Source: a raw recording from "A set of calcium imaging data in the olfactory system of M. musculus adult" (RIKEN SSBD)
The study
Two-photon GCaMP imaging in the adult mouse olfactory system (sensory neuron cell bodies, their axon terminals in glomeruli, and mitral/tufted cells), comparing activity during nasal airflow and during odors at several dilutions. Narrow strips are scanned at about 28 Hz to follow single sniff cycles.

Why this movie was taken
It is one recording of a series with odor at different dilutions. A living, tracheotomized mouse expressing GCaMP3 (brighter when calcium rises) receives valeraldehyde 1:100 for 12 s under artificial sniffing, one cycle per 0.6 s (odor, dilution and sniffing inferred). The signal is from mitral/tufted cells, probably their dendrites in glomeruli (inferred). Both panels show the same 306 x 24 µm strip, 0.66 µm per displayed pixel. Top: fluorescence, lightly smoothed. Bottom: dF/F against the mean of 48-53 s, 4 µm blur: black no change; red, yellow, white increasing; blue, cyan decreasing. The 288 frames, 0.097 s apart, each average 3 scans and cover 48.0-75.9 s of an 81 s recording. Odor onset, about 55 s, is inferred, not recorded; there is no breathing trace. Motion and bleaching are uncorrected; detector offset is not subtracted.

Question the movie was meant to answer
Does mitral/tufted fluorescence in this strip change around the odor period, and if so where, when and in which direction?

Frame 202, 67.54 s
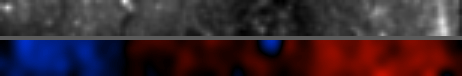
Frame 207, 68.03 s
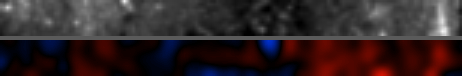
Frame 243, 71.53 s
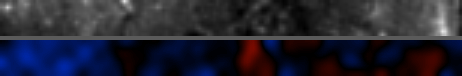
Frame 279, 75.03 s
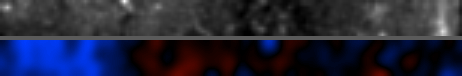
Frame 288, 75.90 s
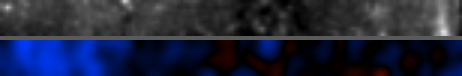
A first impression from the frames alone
One glomerular territory loses its airflow rhythm after odor while its neighbours keep theirs. Seen: before odor this flank swings about 6-7% either way every 0.6 s. It still cycles late in odor, but the rhythm falls to about a fifth by 68-71.5 s and to about 1% by 72-75 s. The other two territories keep a faint 0.6 s rhythm, so airflow probably continued. Inference: the late-odor cycles may already have been residual odor drive, with the airflow response lost during odor and exposed only at offset. The roughly 0.1 s earlier peak phase during odor fits that. Odor would then cross-adapt the mechanosensory response of the same sensory neurons, which is plausible because both are thought to share a transduction cascade. Lingering presynaptic or postsynaptic inhibition is the main alternative.

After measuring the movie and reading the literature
One glomerulus nearly stops following airflow after odor
After 12 s of a strong smell, one patch of a mouse's olfactory bulb that had pulsed clearly with every artificial sniff nearly stopped pulsing for the remaining 8 s, in 4 of 4 recordings of the same field, while the next patch kept its weak pulse and a third kept a reduced one; why is not known.

What is missing comes first. There is no airflow trace, no clean-air or other-dilution movie, no sensory-terminal imaging and no drug. The proposed cause therefore cannot be tested here; only the observation can.

The observation stands in 4 of 4 recordings of one field. Before odor the left territory pulses at 1.67 Hz, once per inferred artificial sniff, with 11-12% amplitude. In equal 3.5 s windows after odor it never exceeds 2.0, 5.0, 2.8 and 5.1% in the four trials, against a pre-odor minimum of 10.8%. Averaged in phase it goes from 11.6% to 2.7% and then 1.0%. These are repeats of one territory, so they show repeatability, not generality.

'Its neighbours keep theirs' needs narrowing. The middle keeps its faint rhythm in 4 of 4. The medial edge of the right territory keeps most of it. The right core falls in 4 of 4, by about a third to a half. The left territory is the extreme case, not the only one.

The faint neighbouring rhythm is the only evidence that air still moved. It looks neural: near-antiphase in middle and right with sharp borders, unchanged by registration, and spatially like the odor rhythm rather than like fine structure. Axial motion is unlikely, not excluded. Averaging three scans, gamma and smoothing treat before and after alike and could not create the loss. The excerpt ends at 75.9 s, so recovery is unseen within a trial, but each recording starts with a full rhythm.

The mean does not simply follow the rhythm. It dips at offset, rebounds to 1.02-1.15 of baseline with little rhythm, then falls to about 0.7.

The cause is open. Cross-adaptation is plausible because mechanical responses need cAMP production (PMC7198493). The nearest opened result is lasting habituation of glomerular odor responses with a peripheral origin (PMC4585128); what is new is loss of a clean-air sniff rhythm in one territory. Against simple sensory silencing are the rebound and the middle territory, which responds to odor yet keeps its rhythm. Trace odor as the pre-odor drive, or long bulbar inhibition, fit as well. The phase advance offered as evidence (0.16-0.18 cycle) also occurs, smaller, in both neighbours, and an intact airflow component plus an odor component fits equally.

The likely source, Iwata et al. 2017, could not be read and may plot these traces. I found no report of the effect in the open papers read.

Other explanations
1. Lingering inhibition in the bulb (local, lateral or centrifugal), about 0.32. For: postsynaptic signal, rebound then second fall, mainly one territory. Against: at least 8 s is long for GABA-B (established knowledge); suppression usually presynaptic (PMC8059884). Not tested.
2. Airflow weakened or stopped, about 0.08. For: no airflow trace; C core fell in 4 of 4, C edge in 2 of 4. Against: B unchanged in 4 of 4, C edge mean retained 73-84%.
3. Neighbours' rhythm is motion, so airflow could have stopped, about 0.04. Against: B and C in near-antiphase with sharp borders; registration changes nothing; their post-odor maps match the odor-rhythm maps (0.88 B, 0.90 C edge, 0.68 C core) and hardly follow fine structure (r -0.15 to 0.20). Axial motion is made unlikely, not excluded. A's own small residue does follow fine structure moderately (r about 0.4), so part of it may be motion, which would make the loss larger.
4. Focus drift out of A, about 0.03. Fine-structure correlation pre to late falls from 0.98-0.99 to 0.78-0.85 in A, but equally in B (0.77-0.85) and C (0.74-0.89); full rhythm is back in each recording.
5. Indicator nonlinearity, about 0.03 as sole cause: F is at or above baseline near 69-71 s; may add after 72 s. Local normalisation still gives 1.2-3.8%.
6. Decay with time regardless of odor: flat 11-12% until 54.6 s, drop follows odor offset in 4 of 4; not excluded without clean-air trials.

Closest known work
Nearest opened: PMC4585128: 30 s odor lowers later glomerular odor responses for minutes, nerve-evoked responses unchanged. Same: glomerular response reduced after odor, peripheral cause. New here: the lost signal is a spontaneous clean-air sniff rhythm, in one territory, with a rebound of the mean.
PMC7198493 (opened): mechanical and odor responses share cAMP; OMP-knockout cells are silenced, heterozygotes keep firing. No odor-then-airflow test in the passages read.
PMC8059884 (opened): mitral/tufted suppression mirrors presynaptic glutamate; inhalation coupling falls with concentration, measured during odor.
PMC13116878 (opened): glomerulus-specific basal activity partly airflow-driven.
PMC6597857 (opened): clean-air inhalation responses and suppression.
PMC5719977 (opened): mitral adaptation to background odor. PMC7378796 (opened): sniff-locking. PMC3027679 (opened): nasal airflow alone gives mitral/tufted respiratory patterning. PMC4672005 (opened): odor adaptation.
Not readable: Iwata 2017 (not found); PMC4299258 Connelly 2015 and PMC3761593 Patterson 2013, odor afterimage, which could contain this or something closer.

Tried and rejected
Lateral motion (registration leaves amplitudes unchanged), saturation and repeated frames, selective loss of focus, a shift of the rhythm to another frequency (spectra), unequal window lengths, total loss of airflow. Phase advance as proof that airflow drive was lost during odor: rejected as non-specific.

Processing: each frame averages 3 scans (10.3 frames/s), so 1.67 Hz is well sampled and any attenuation is the same before and after. The 0.8 gamma was inverted; smoothing and 8-bit depth are constant. Offset is not subtracted, which alters percentages but not the before/after ratio. The gray panel was used, not the colour dF/F. The excerpt (48-75.9 of 81 s) hides recovery and earlier history, so 'at least 8 s' is a lower limit.

The second fall of A occurred at 72.9, 72.1, 71.3, 70.4 s in files 7 to 10; file order as trial order is assumed and n is 4.

